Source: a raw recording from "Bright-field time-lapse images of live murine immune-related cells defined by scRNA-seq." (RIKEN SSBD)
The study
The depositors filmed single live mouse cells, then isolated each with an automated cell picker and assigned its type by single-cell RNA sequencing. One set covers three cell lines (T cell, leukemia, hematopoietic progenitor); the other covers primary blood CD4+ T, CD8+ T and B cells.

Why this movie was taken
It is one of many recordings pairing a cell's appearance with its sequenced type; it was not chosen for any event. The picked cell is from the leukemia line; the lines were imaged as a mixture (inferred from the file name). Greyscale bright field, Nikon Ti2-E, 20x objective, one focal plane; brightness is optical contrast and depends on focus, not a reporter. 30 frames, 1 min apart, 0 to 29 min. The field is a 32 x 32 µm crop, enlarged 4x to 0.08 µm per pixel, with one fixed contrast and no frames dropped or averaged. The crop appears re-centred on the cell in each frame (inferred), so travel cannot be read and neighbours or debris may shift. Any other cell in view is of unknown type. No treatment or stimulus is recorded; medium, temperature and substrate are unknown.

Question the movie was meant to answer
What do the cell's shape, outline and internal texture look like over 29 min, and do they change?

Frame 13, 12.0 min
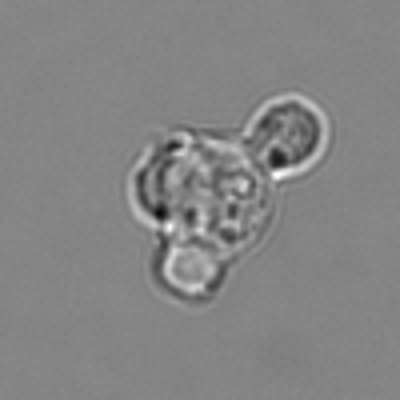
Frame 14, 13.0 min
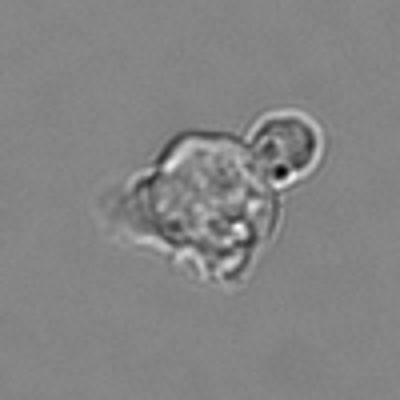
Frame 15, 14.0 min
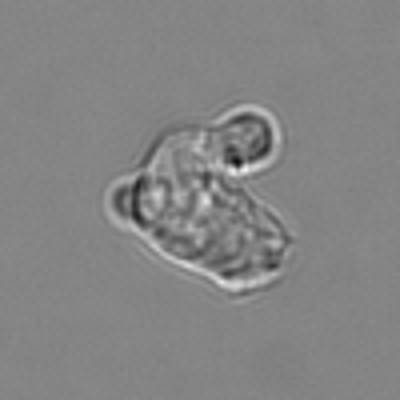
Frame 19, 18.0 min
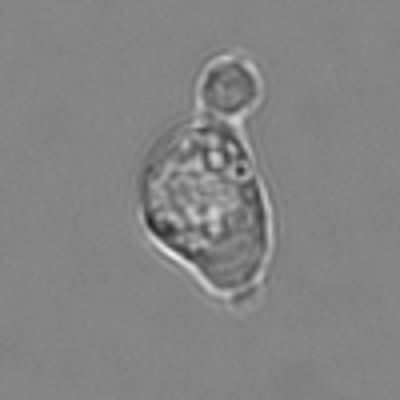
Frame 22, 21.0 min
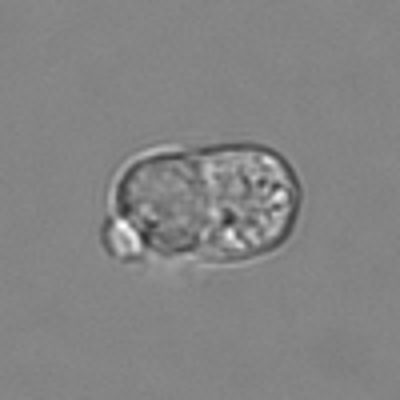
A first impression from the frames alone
Protrusions alternate between ragged folds and smooth filled lobes in nearly every successive frame. Frames: the active margin is ragged or folded at 11, 13, 15, 17 (irregular tip), 19, 24, 26 and 28 min. It is smoother and lobe-like at 12, 14 (blunt, slightly wrinkled), 16, 18, 20, 25 and 27 min. In several pairs the smooth lobe stands about where the folds stood a minute earlier (11-12, 15-16, 17-18, 19-20, 24-25, 26-27 min; also 5-6 min). At 21-23 min the sequence breaks, and at 28-29 min the sheet is withdrawn instead of filled. Established knowledge: actin reassembly and myosin contraction can wrinkle a retracting bleb, and pressure can inflate a weakened patch of cortex. Inference: the cell may run a repeating protrusion cycle in which an actin ruffle marks or weakens a site, cytoplasm fills it, and contraction wrinkles it again. The notes treat these as separate events and never describe a ruffle-then-fill order. The apparent period of about 2 min equals the sampling limit, so the real cycle could be faster and aliased. The labels were assigned after seeing the sequence.

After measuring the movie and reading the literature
Leukemia cell mixes ruffled and smooth protrusions irregularly
One crawling mouse leukemia cell makes both ragged folds and smooth rounded bulges, but their minute-by-minute alternation is convincing in only about 10 of 30 frames, which were picked after the fact, and no ruffle-then-fill order could be measured.

The claimed cycle is not supported: no whole-movie test of alternation is significant, and the test of order, fold first and lobe after, came out negative. What is real is a restless amoeboid cell that makes two kinds of protrusion: thin ragged sheets (clearest at 5, 13, 15, 19 and 28 min) and smoother lobes (6, 12, 16, 18 and 20 min).

Do they take turns? All 30 frames were shuffled, rotated, mixed with 30 of a sister cell and scored. The scores matched the reader's labels and alternated perfectly over 10 of 30 frames, 11-20 min (p=0.004), and strongly over 11-29 min (p=0.003). But I had already seen the labels, and these windows were picked because they alternate. The whole movie gives p=0.08, or 0.11 after allowing for choice of the best ten frames. Outline measures separate the two classes weakly (AUC about 0.8, p=0.07) and show no significant alternation. Their zigzag at 11-20 min survives in two of five settings, and a nearly round progenitor gives one just as long. Few frames mean low power, so a modest tendency remains possible.

The two forms are not exclusive: in 5 frames (12, 20, 22, 25, 27 min) a lobe carries, or stands beside, folds or a thin sheet.

By eye, several ragged sites hold a lobe a minute later. A persistent front predicts that whatever the order. Run forward and backward in time, forward was closer in 12 of 27 frames here (p=0.60) and 51 of 107 across four leukemia cells (p=0.28). The site finder misses some obvious cases, so this negative is weak.

All three sister leukemia movies show ragged and smooth margins; the one T-line and one progenitor movie lack such folds, bar faint sheets in the latter. No sister alternates reliably, though plate3_75 looks alternating at 1-8 min by unblinded eye.

Cropping, recentring and enlargement could not make micrometre-sized folds, but they blur site matching. One focal plane and one frame a minute could create apparent switches, as sheets tilt or faster events are skipped; bleb growth takes tens of seconds.

The best account is ordinary mixed ruffling and lobe formation, undersampled. The nearest paper opened shows fish progenitors alternating bleb-rich and actin-rich phases; sheets and rosettes in HL-60 cells and combined protrusions are also in print. The record reports no protrusion analysis. Actin, pressure and contraction are untested in bright field. Imaging every 2-5 s with F-actin and membrane labels would decide.

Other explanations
1) Reader's cycle (fold weakens a site, cytoplasm fills it, contraction wrinkles it), about 8%. For: ten-frame order and by-eye same-site pairs 11-12, 15-16, 19-20, 24-25, 26-27 and 5-6 min (unblinded). Against: coexistence in 5 frames, no forward order, failures the reader already noted at 21-23 and 28-29 min. Raw within-60-degree counts in the three sisters lean forward (11/29 v 7/29, 12/26 v 7/28, 13/28 v 9/29) but the paired test does not (39/80, p=0.23).
2) A regular but faster protrusion turnover, aliased by the 1-min frames, about 10%. Not testable here.
3) Focus or tilt: the cell lifts (strong bright/dark contrast at 0, 1, 8, 9, 23 min), and one focal plane can show a sheet flat or edge-on. About 5% as main cause; it could add false switches. Folds at 5, 19 and 28 min are seen without such contrast.
4) Recentring, cropping or 4x enlargement, about 2%: affects site matching and the cut cell at 10 min, not micrometre-sized folds.

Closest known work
Nearest: PMC5010735 (opened): zebrafish mesendoderm progenitors form both blebs and actin-rich protrusions and alternate runs (about 5 min) with bleb-rich tumbles (about 3 min), durations exponential. Same: alternation of two protrusion kinds in single cells. Differs: fish cells in vivo, F-actin label, irregular phases, no fold-then-fill at one site in the passages read.
PMC5614560 (opened): HL-60 neutrophil-like cells make thin sheets and rosettes, hard to recognise in 2D projections; cites cells that rapidly switch protrusion types. Differs: human, labelled, separates sheets from blebs.
PMC3989058 (opened): review; blebs and lamellipodia at the same time or rapidly switching (Walker cells). No 1-min alternation.
PMC9337749 (opened): review; bleb growth in tens of seconds, then retraction or a consecutive bleb; more blebbing at sites with microspikes or filopodia, the nearest precursor to an actin structure marking a bleb site. Filopodia, not ruffles.
PMC9763939 (opened in passages): B-cell leukemia amoeboid migration; nothing on alternation in those passages. PMC4136620 could not be opened.
Left as new: only the unproved ruffle-then-fill order at one site in a mouse leukemia cell.

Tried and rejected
Outline bending, local curvature, notch depth, contour deviation, margin texture and solidity: none alternates significantly, whole movie or 11-29 min. Zigzag and best-window scans under five settings: not robust; one setting came close in this movie (13 frames, p=0.052), but the same setting gave 14 frames (p=0.032) in the nearly round progenitor, so such runs arise without these protrusions. Same-site permutation: p=0.09; forward-versus-reverse paired test: 12/27, p=0.60 here; sisters 17/28, 11/25 and 11/27, none significant. Semi-blind scoring supports the labels but I had seen them first. Saturation is mainly at 0, 1, 8, 9 and 23 min, mostly outside the claimed sequence.

